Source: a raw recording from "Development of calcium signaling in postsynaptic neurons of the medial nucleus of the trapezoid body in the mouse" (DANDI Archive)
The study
The MNTB is an auditory brainstem relay of glycinergic neurons, each driven by a giant glutamatergic synapse, the calyx of Held. The authors imaged calcium in brainstem slices from mice aged one day to three weeks, spanning hearing onset (about day 12), during receptor agonists or trains of electrical stimuli, to ask how calcium signalling through transmitter receptors changes with age.

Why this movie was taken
It is one recording of many, not chosen for what it shows, and may be uneventful. NMDA, agonist of NMDA-type glutamate receptors, was applied to a slice from a male mouse at postnatal day 14; dose and application times are not stored. Widefield GCaMP fluorescence brightens as calcium rises. Left: fluorescence, not corrected for bleaching. Right: dF/F from the first 40 s, with a rough bleaching correction (black -8.4%, dark grey none, white +25.1%); the correction uses the last 40 s, so slow or lasting changes may be distorted. Motion is uncorrected: paired light and dark edges suggest movement, bands or uniform shifts may be optical, slowly darkening cells may be bleaching. Every second raw frame is shown, about 6 s apart, 0 to 595.1 s; pixels binned 4x4. Spatial scale unknown; the view may be rotated or mirrored.

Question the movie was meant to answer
Does fluorescence change in the MNTB during the NMDA recording, and if so when, where and for how long?

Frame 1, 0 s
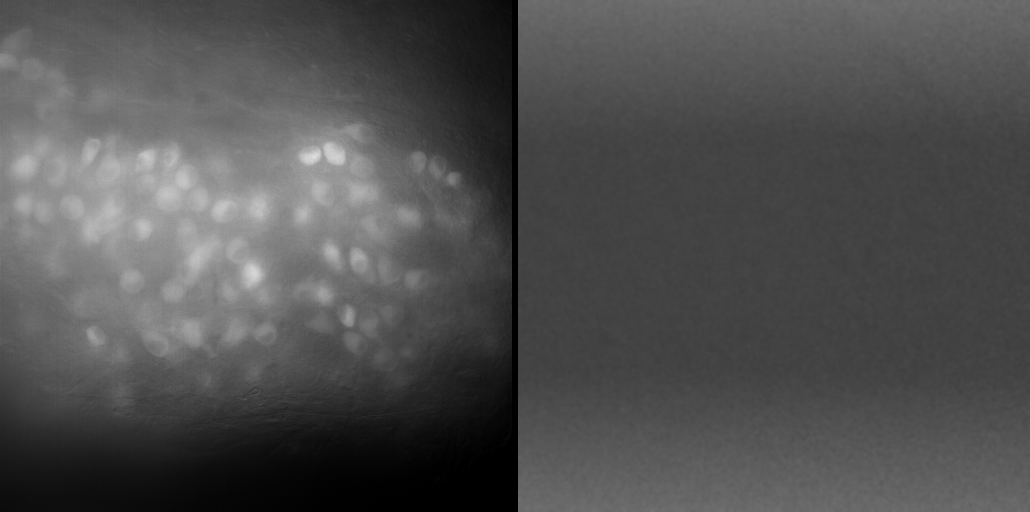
The MNTB principal neurons are at rest, forming a band of several dozen rounded, GCaMP-filled cell bodies across the slice, with blurred ones lying deeper. A few somata have a dimmer centre, probably a nucleus that holds less GCaMP. Some are much brighter than their neighbours, but resting brightness mixes indicator expression, depth and calcium, so it does not identify active cells.

In the intact brain, each neuron is driven by one calyx of Held, whose glutamate opens fast AMPA receptors and slower NMDA receptors. The neuron fires with precise timing and releases glycine onto other auditory nuclei. NMDA bypasses calyx release and acts directly on NMDA receptors, which admit calcium when agonist and co-agonist are bound and depolarisation relieves magnesium block. Spikes and voltage-gated calcium channels could add to the rise, while pumps, exchangers and stores clear it.

At P14, about two days after hearing onset, this input is being refined. In other work the NMDA current at this synapse is described as shrinking with maturation [PMC9200272], while its decay speeds up and the receptors shift toward GluN2C [PMC4929335]. The experiment therefore asks how much NMDA-driven calcium entry remains.

No cell-shaped signal stands out in the dF/F view; the paler bands along two tissue margins cross cell-poor areas and are probably optical. This is a baseline, with no response visible yet.

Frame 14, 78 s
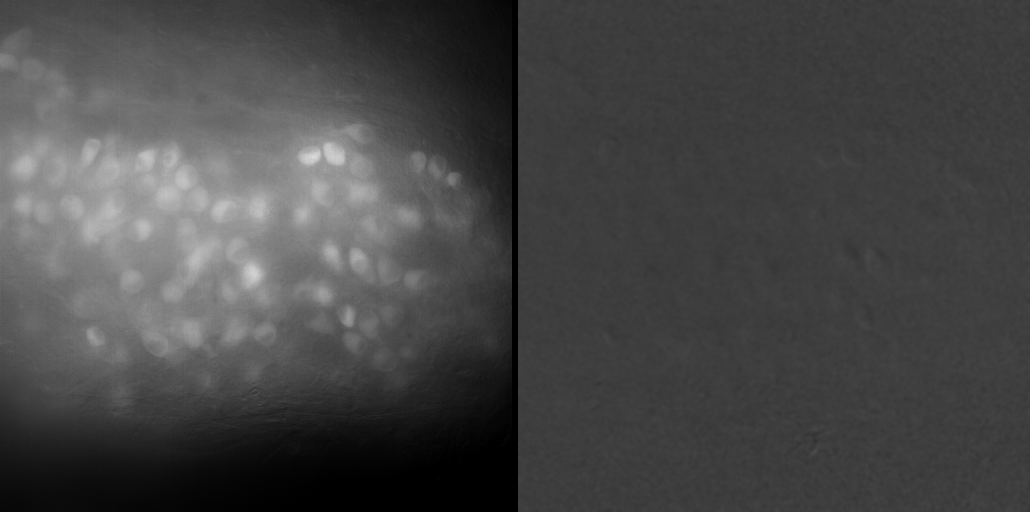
The principal neurons stay at resting calcium through 78 s: no soma, and no group of somata, brightens as a filled cell shape in dF/F, and the fluorescence pattern across the nucleus is unchanged. Any calcium entering through NMDA receptors is therefore being cleared as fast as it arrives, is too small for GCaMP to report here, or has not begun because the agonist has not reached the cells. With application time unknown, this cannot yet be read as a lack of functional receptors.

From about 54 s, faint paired light and dark edges outline a few bright somata and also fibre texture outside the cell band, so the slice is probably shifting slightly; swelling or a solution change could do this, but neither is shown. The marginal bands fade, reverse and return within seconds, regardless of where cells lie, which supports the earlier optical reading.

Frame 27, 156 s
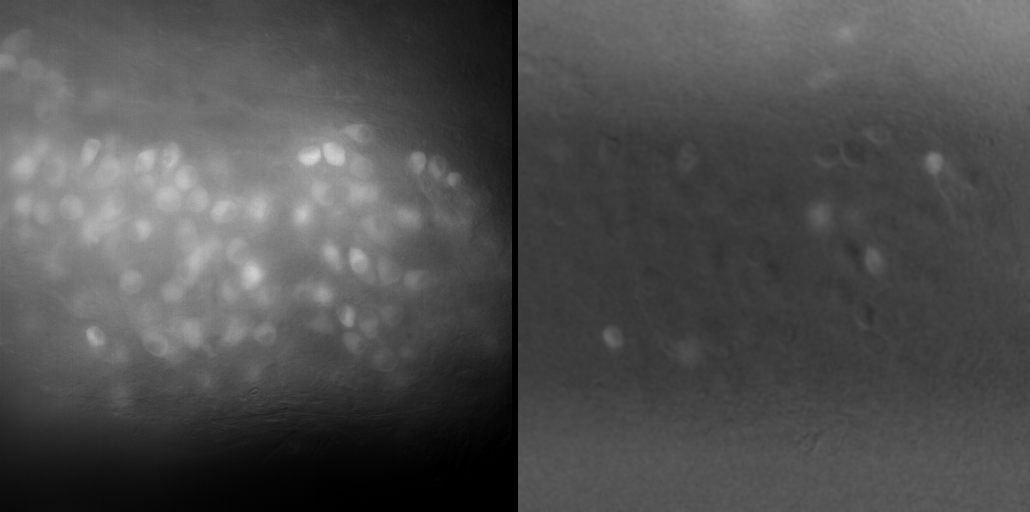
A small, scattered subset of MNTB neurons now raises its calcium, the first cell-shaped response in this recording. Nothing comparable is visible at 144 s; the first few somata lift at 150 s, and by 156 s about half a dozen brighten as filled shapes in dF/F, by roughly a tenth or less, both in sharp focus and blurred at depth. One soma near the tapered end of the nucleus also shows a thin bright process, probably a neurite sharing the rise, though tissue shift had already marked that area faintly.

The tissue bordering the nucleus responds at the same moment. Along the upper margin its signal climbs several percent within two frames, with a few blurred spots inside it, and the tissue beyond the tip begins to rise too. The opposite margin hardly changes, whereas the optical bands move both margins together, so this is probably calcium in cells or neuropil outside the band.

The filled shapes set the responding neurons apart from neighbours that still show only paired movement edges. The timing suggests that NMDA is reaching the slice, although the application time is unknown and spontaneous activity is not excluded. Responders lie far apart among silent cells, so they probably differ in receptor number, local agonist exposure or depolarisation; the first cells to lose magnesium block could then add calcium through voltage-gated channels.

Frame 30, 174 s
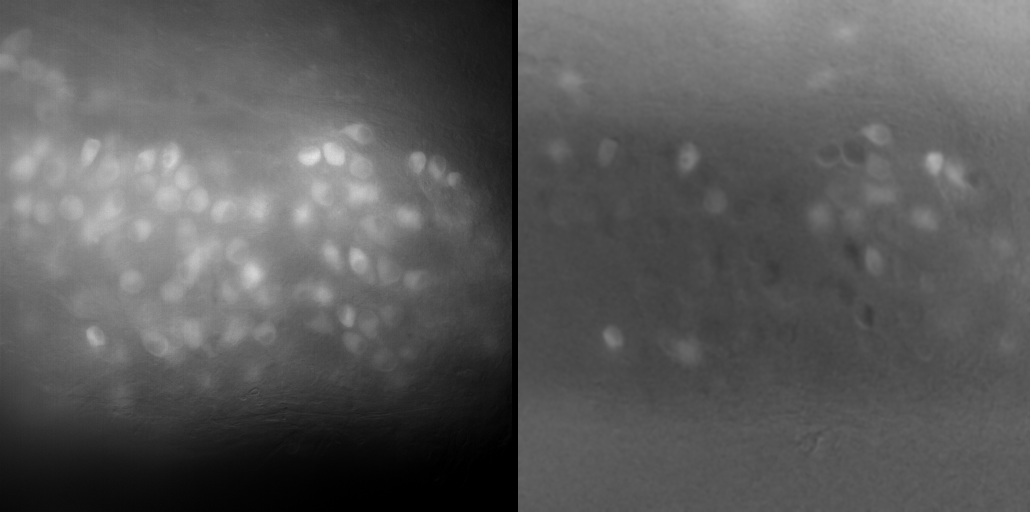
The calcium response is spreading through the nucleus by recruiting neurons one after another, while the first responders hold most of their rise. At 162 s a soma beside the brightest responder joins. By 168–174 s several more fill in near the tapered end, as do cells along the opposite part of the band and one in the outlying group, bringing the total to roughly fifteen to twenty. One soma brightens around a dimmer centre, as expected if GCaMP is largely excluded from its nucleus.

No responder clearly returns to baseline over these 18 s, so calcium entry is probably outpacing or balancing clearance. Staggered, sustained onsets fit NMDA building up in the tissue better than brief spontaneous firing.

A diffuse rise also continues in the tissue along the upper margin and around the tip, about 6–9% above its level just before the response, while the middle of the band has gained only about 2%. The rise is uneven across the field and includes the tissue beyond the tip, where the optical bands do not reach, so it is mostly real. It suggests that the slice responds first on that side, perhaps because agonist arrives there first or because neuropil there is more sensitive. Individual somata still do not light up as a clean front, so depth and each cell's receptor number or excitability probably add to the delay. Two of the brightest resting somata still show only movement edges, so resting brightness does not predict response.

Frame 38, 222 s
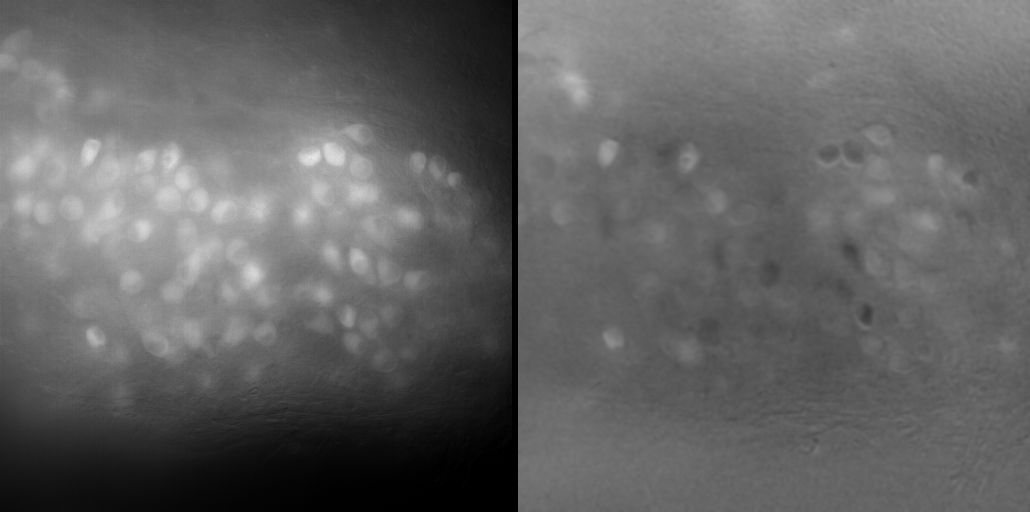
The MNTB response has become asynchronous, with calcium falling in some early responders while it is still climbing in others. The brightest soma near the tapered end drops between 180 and 192 s and then keeps roughly half of its contrast with the surrounding tissue. A blurred soma at the opposite end fades by about 198 s. Over the same period one soma along the band's upper edge brightens until about 210 s and then levels off, and the response in the outlying group strengthens and extends to an adjoining cell. Several other responders, including the one with the dimmer centre, remain raised.

A simple agonist washout should lower all cells together, so the mixture points to cell-specific balance: probably NMDA receptor desensitisation, calcium-dependent inactivation or faster extrusion in the fading cells, and later agonist arrival or depolarisation in the rising ones. Some somata stand out as dark filled shapes. Their own fluorescence is still close to or slightly above rest, so most of them look dark because the cells and neuropil around them have brightened, not because their calcium has fallen below rest.

The diffuse rise around the upper margin and tip has stopped growing, while the middle of the band keeps gaining slowly. Scattered light from this makes the faintest new responders uncertain.

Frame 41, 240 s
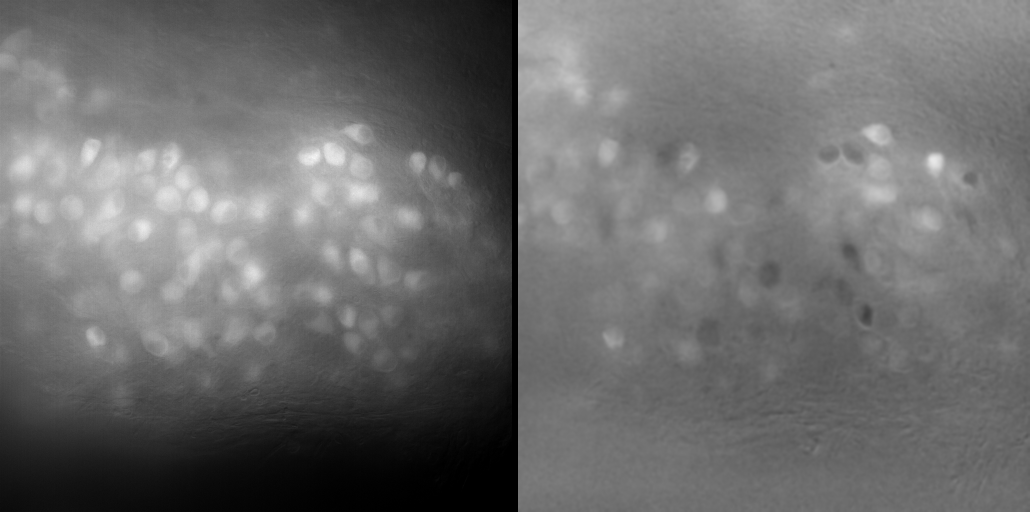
The MNTB response enters a second, stronger stage, and several of the cells leading it are early responders raising their calcium again. A mid-band soma that had lit briefly around 168 s and sunk back rises from about 222 s to a bright, filled shape by 234 s. The soma at the upper edge of the cluster toward the tapered end, also active at 162–174 s, climbs again over 234–240 s along with cells below it. The brightest first responder, near the tip, had lost about half its contrast and now jumps from about 13% to 20% above rest within one 6 s step. The outlying group strengthens and gains another blurred cell. The upper-edge soma that had levelled off loses contrast mainly because its surroundings brighten; its own signal does not fall.

A second rise in the same neurons shows that their earlier fade was not a lasting loss of NMDA responsiveness, so complete desensitisation is unlikely. Such abrupt jumps from a held rise suggest a threshold: NMDA current probably depolarises the cell until magnesium block lifts and spikes or voltage-gated channels add calcium. A further rise in agonist or a recurrent network burst could contribute, but the staggered onsets argue against one shared burst. Agonist washout is unlikely so far. The haze around active groups probably comes from deeper cells and neuropil. The dark somata still show no rise of their own.

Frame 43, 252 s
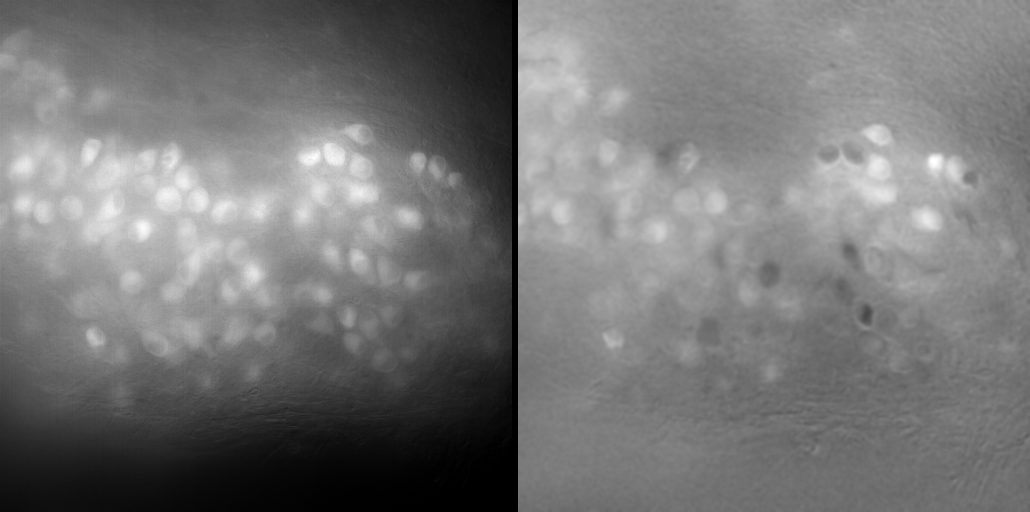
The second stage keeps growing, and calcium now rises in neurons directly beside cells that are already active. In the cluster toward the tapered end, the soma below the upper-edge responder climbs through 246 s to a bright, filled shape by 252 s, and another lower in the cluster strengthens in step. Near the tip, the neighbour of the soma that jumped earlier fills in mainly between 246 and 252 s; it too had responded around 162–174 s and faded. In mid-band, a cell beside the earlier leader rises gradually while the leader climbs more slowly, so the two draw closer.

This adjacency could reflect shared agonist exposure, or potassium or glutamate released by active cells that helps depolarise their neighbours. However, two dark somata touching the active cluster gain no more than the haze around them, so proximity alone is not enough; receptor number, excitability or cell health probably also matters. More cells brighten at the band's opposite end and in the outlying group. The spreading haze there probably includes deeper cells and neuropil, because the central band has risen about 8% since 222 s, roughly twice the gain of the cell-poor tissue beyond the tip.

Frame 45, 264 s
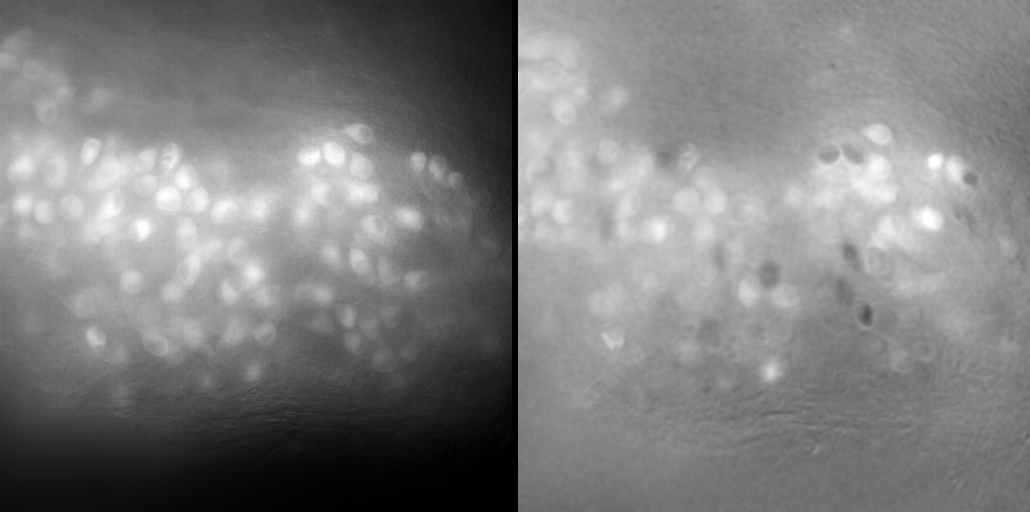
Calcium recruitment now reaches the edge of the nucleus opposite the earlier upper-edge responders, so the second stage is becoming nucleus-wide. A blurred soma at that margin, faintly raised at 252 s, climbs through 258 s to a bright, filled shape by 264 s. Two somata flanking a persistently dark cell also fill in, one ahead of the other, while another mid-band soma and the one below the tip strengthen further. The earlier mid-band leader is still rising slowly, but its neighbour has nearly caught up, and the upper-edge soma of the cluster has reached a plateau; both lose contrast because the tissue around them brightens.

Continued recruitment suggests that NMDA is still present and that less sensitive or less exposed cells are reaching the depolarisation needed to relieve magnesium block. The haze now thickens more within the cell band than in most cell-poor tissue, favouring out-of-focus somata and dendrites over a purely optical shift, although scattered light from bright cells must contribute. The dark cells still show no rise of their own beyond this haze.

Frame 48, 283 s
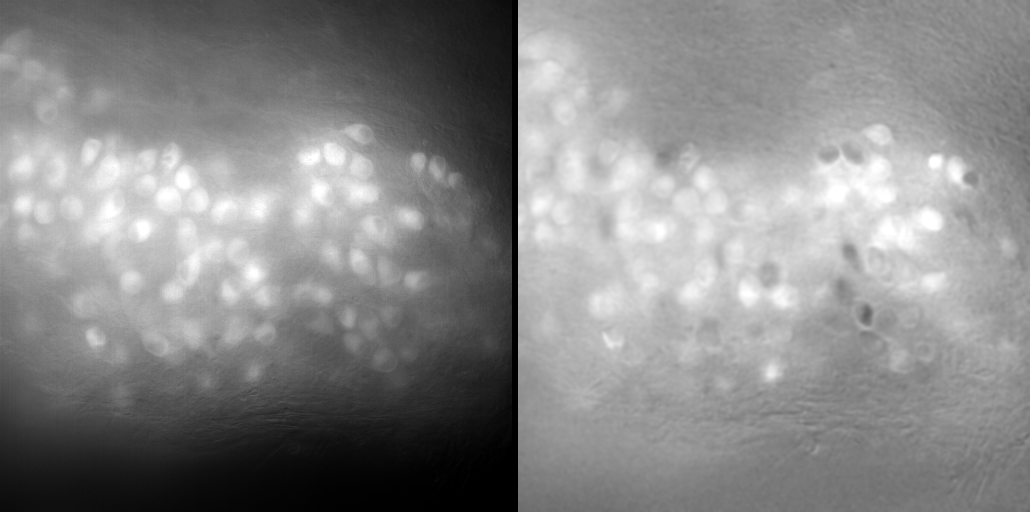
MNTB neurons are now raising their calcium together across most of the cell band, turning staggered recruitment into a broad, sustained response. The two somata flanking the darkened mid-band cell strengthen mainly between 270 and 277 s, and the later one nearly catches up. Neighbouring mid-band cells fill in by 277–283 s, one around a dimmer centre. The tapered-end cluster and outlying group also intensify, while the soma at the opposite margin holds its rise.

Continued gain alongside held responses suggests that NMDA-driven entry, probably with voltage-gated calcium entry, still exceeds clearance in most cells. At 277 s the cell-poor tissue below the band darkens while these somata brighten, so their rise cannot be a uniform optical shift; the added haze at 283 s is less certain because that tissue lightens too.

Several darkened somata remain distinct, although the mid-band one pales slightly, perhaps from its neighbours' scattered light. They may lack a detectable response through low receptor number or poor health, or have one masked by bleaching or focus shift.

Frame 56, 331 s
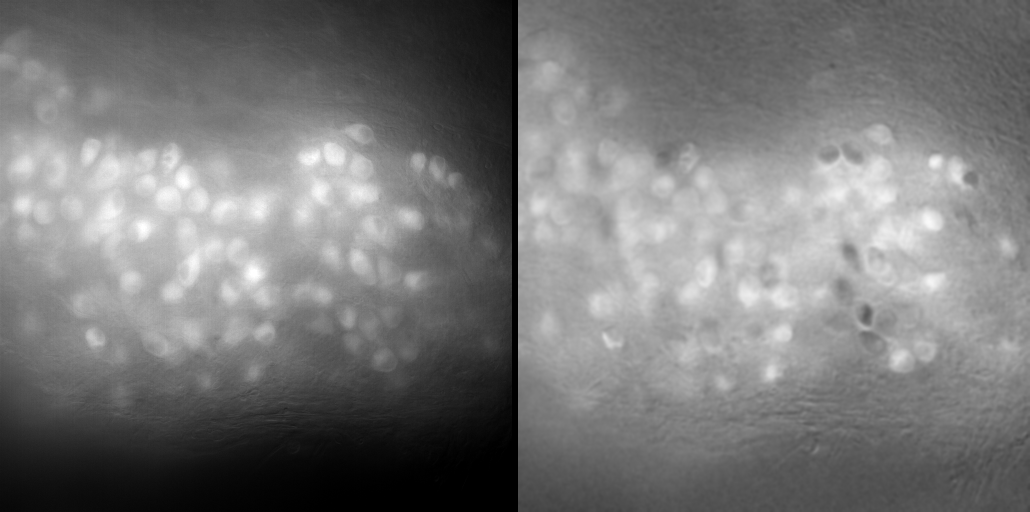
The MNTB response is passing its peak, with calcium now falling across most of the nucleus while a few late neurons still climb. The band averages about 18% above rest at 283–289 s and has slipped to roughly 15% by 331 s. The part opposite the tapered end falls a little faster, but the tapered-end part starts down within the same half minute. Against this trend, two neighbouring somata at the lower margin near the tapered end fill in from about 301 s, as does another on the lower side of mid-band, which adds several percent by 331 s.

Clearance therefore probably now exceeds entry in most cells, through receptor desensitisation, calcium-dependent inactivation or falling agonist. A fade shared by the whole band makes the start of washout more plausible than before, with the late risers perhaps sensing NMDA longer or reaching threshold later. Cell-poor tissue darkens sharply at 331 s as an optical band passes, which exaggerates the fading of the outlying group, but the central band lies outside that disturbance and its decline is real. Most somata remain raised.

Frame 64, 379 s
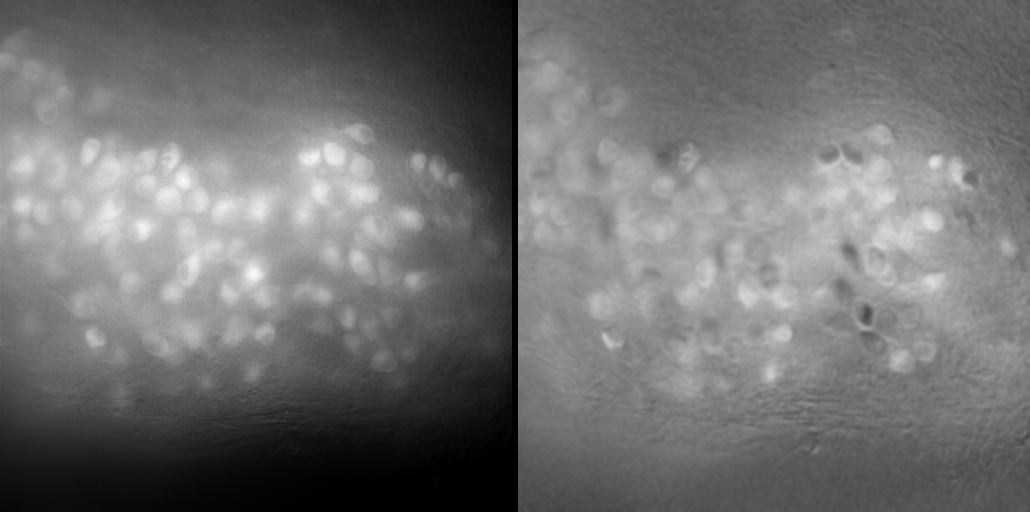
The MNTB response is decaying slowly across the whole nucleus, a little faster opposite the tapered end. There the signal has fallen to about 63% of its peak by 379 s, against about 70% in the tapered-end cluster, so the difference is one of degree. In the faster half, a mid-band soma that was bright at 331 s dims through 355 s and is darker than its surroundings by about 373 s. Blurred somata at the lower margin also sink toward the background, and I see no convincing new recruitment.

The central band loses fluorescence many times faster than it did before the response, so bleaching at the resting rate cannot account for the decline. The darker soma need not be below resting calcium, since haze, bleaching or focus shift could produce that contrast.

Clearance by pumps and exchangers probably now exceeds entry in most cells. The small regional difference fits slightly uneven NMDA washout, but receptor desensitisation or repolarisation restoring magnesium block would also reduce entry. Several neurons, including late risers at the lower margin, keep their contrast with their neighbours, so recovery is far from complete.

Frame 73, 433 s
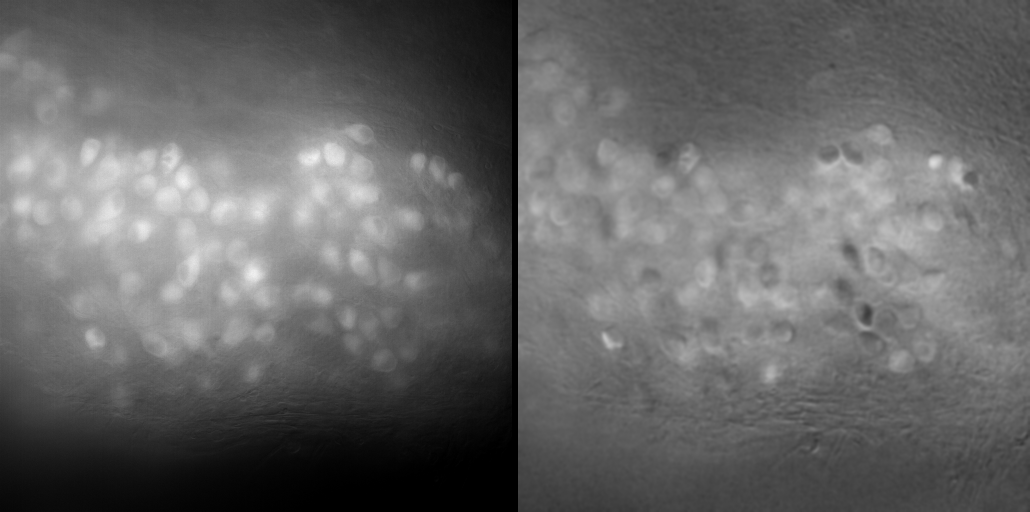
Calcium keeps falling across the nucleus, and individual somata in the tapered-end cluster now lose their contrast as well. By 433 s the central band has a little over half of its peak rise left. A bright soma on the cluster's flank facing the tip starts to dim ahead of its surroundings by about 397 s and is only slightly brighter than they are by 433 s, and the cells below it and near the tip fade over the same period. A late riser on the lower side of mid-band loses its filled shape mainly between 385 and 409 s, leaving little more than an edge by 433 s.

These losses are larger than those of neighbouring somata, so bleaching or a field-wide optical shift cannot explain them. Cells leaving the plateau one by one on top of a shared decline fit NMDA washing out while each neuron drops below its own threshold, probably with repolarisation restoring magnesium block and pumps removing the remaining calcium. Cell-specific desensitisation could still contribute.

Two late-recruited somata at the lower margin remain raised, with only modest decline. The persistent bright crescent at the opposite lower margin is probably a movement edge. No new neurons are recruited, and the dark cells stay dark.

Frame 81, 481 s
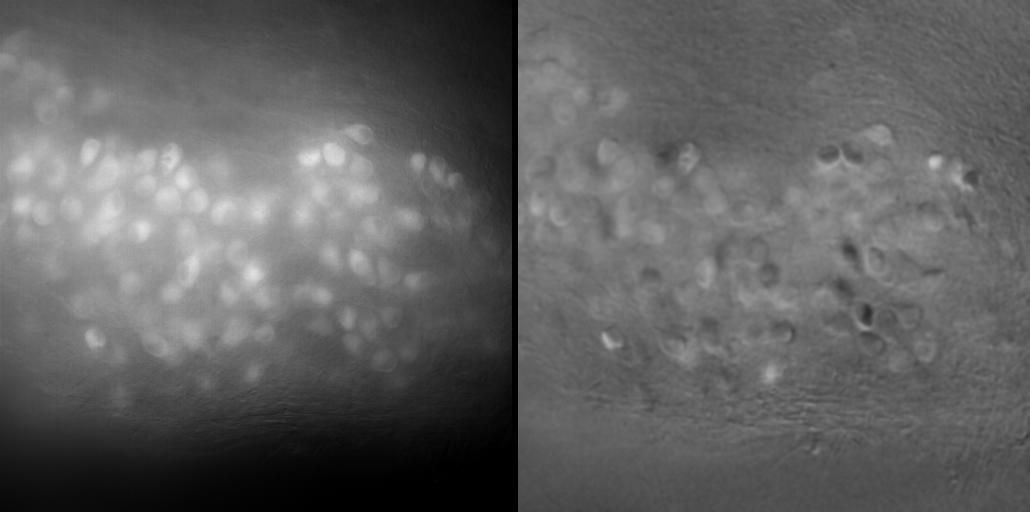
The MNTB neurons are still recovering: calcium keeps falling at an unchanged pace, and even the most persistent late responders begin to clear. The central band is about a third as bright above rest as it was at its peak, so recovery is well advanced but not complete. At the lower margin near the tapered end, one late-recruited soma holds most of its rise through 439 s, then fades in steps from 451 s and by 481 s is barely paler than its surroundings. Its ring-shaped neighbour dims less. The haze through the tapered-end cluster also thins, and a soma toward the tip loses most of its filled shape, as do several mid-band cells.

Cells recruited last are thus among the last to recover, which fits falling NMDA, with magnesium block probably being restored and pumps clearing residual calcium. Desensitisation is still possible.

A compact soma at the lower mid-band margin stays bright, as do a few cells along the upper edge and near the tip. Slower extrusion or lasting depolarisation could explain this, but tissue shift contributes to some of these shapes. Dark somata stand out more in places as the haze lifts, without clear further change of their own.

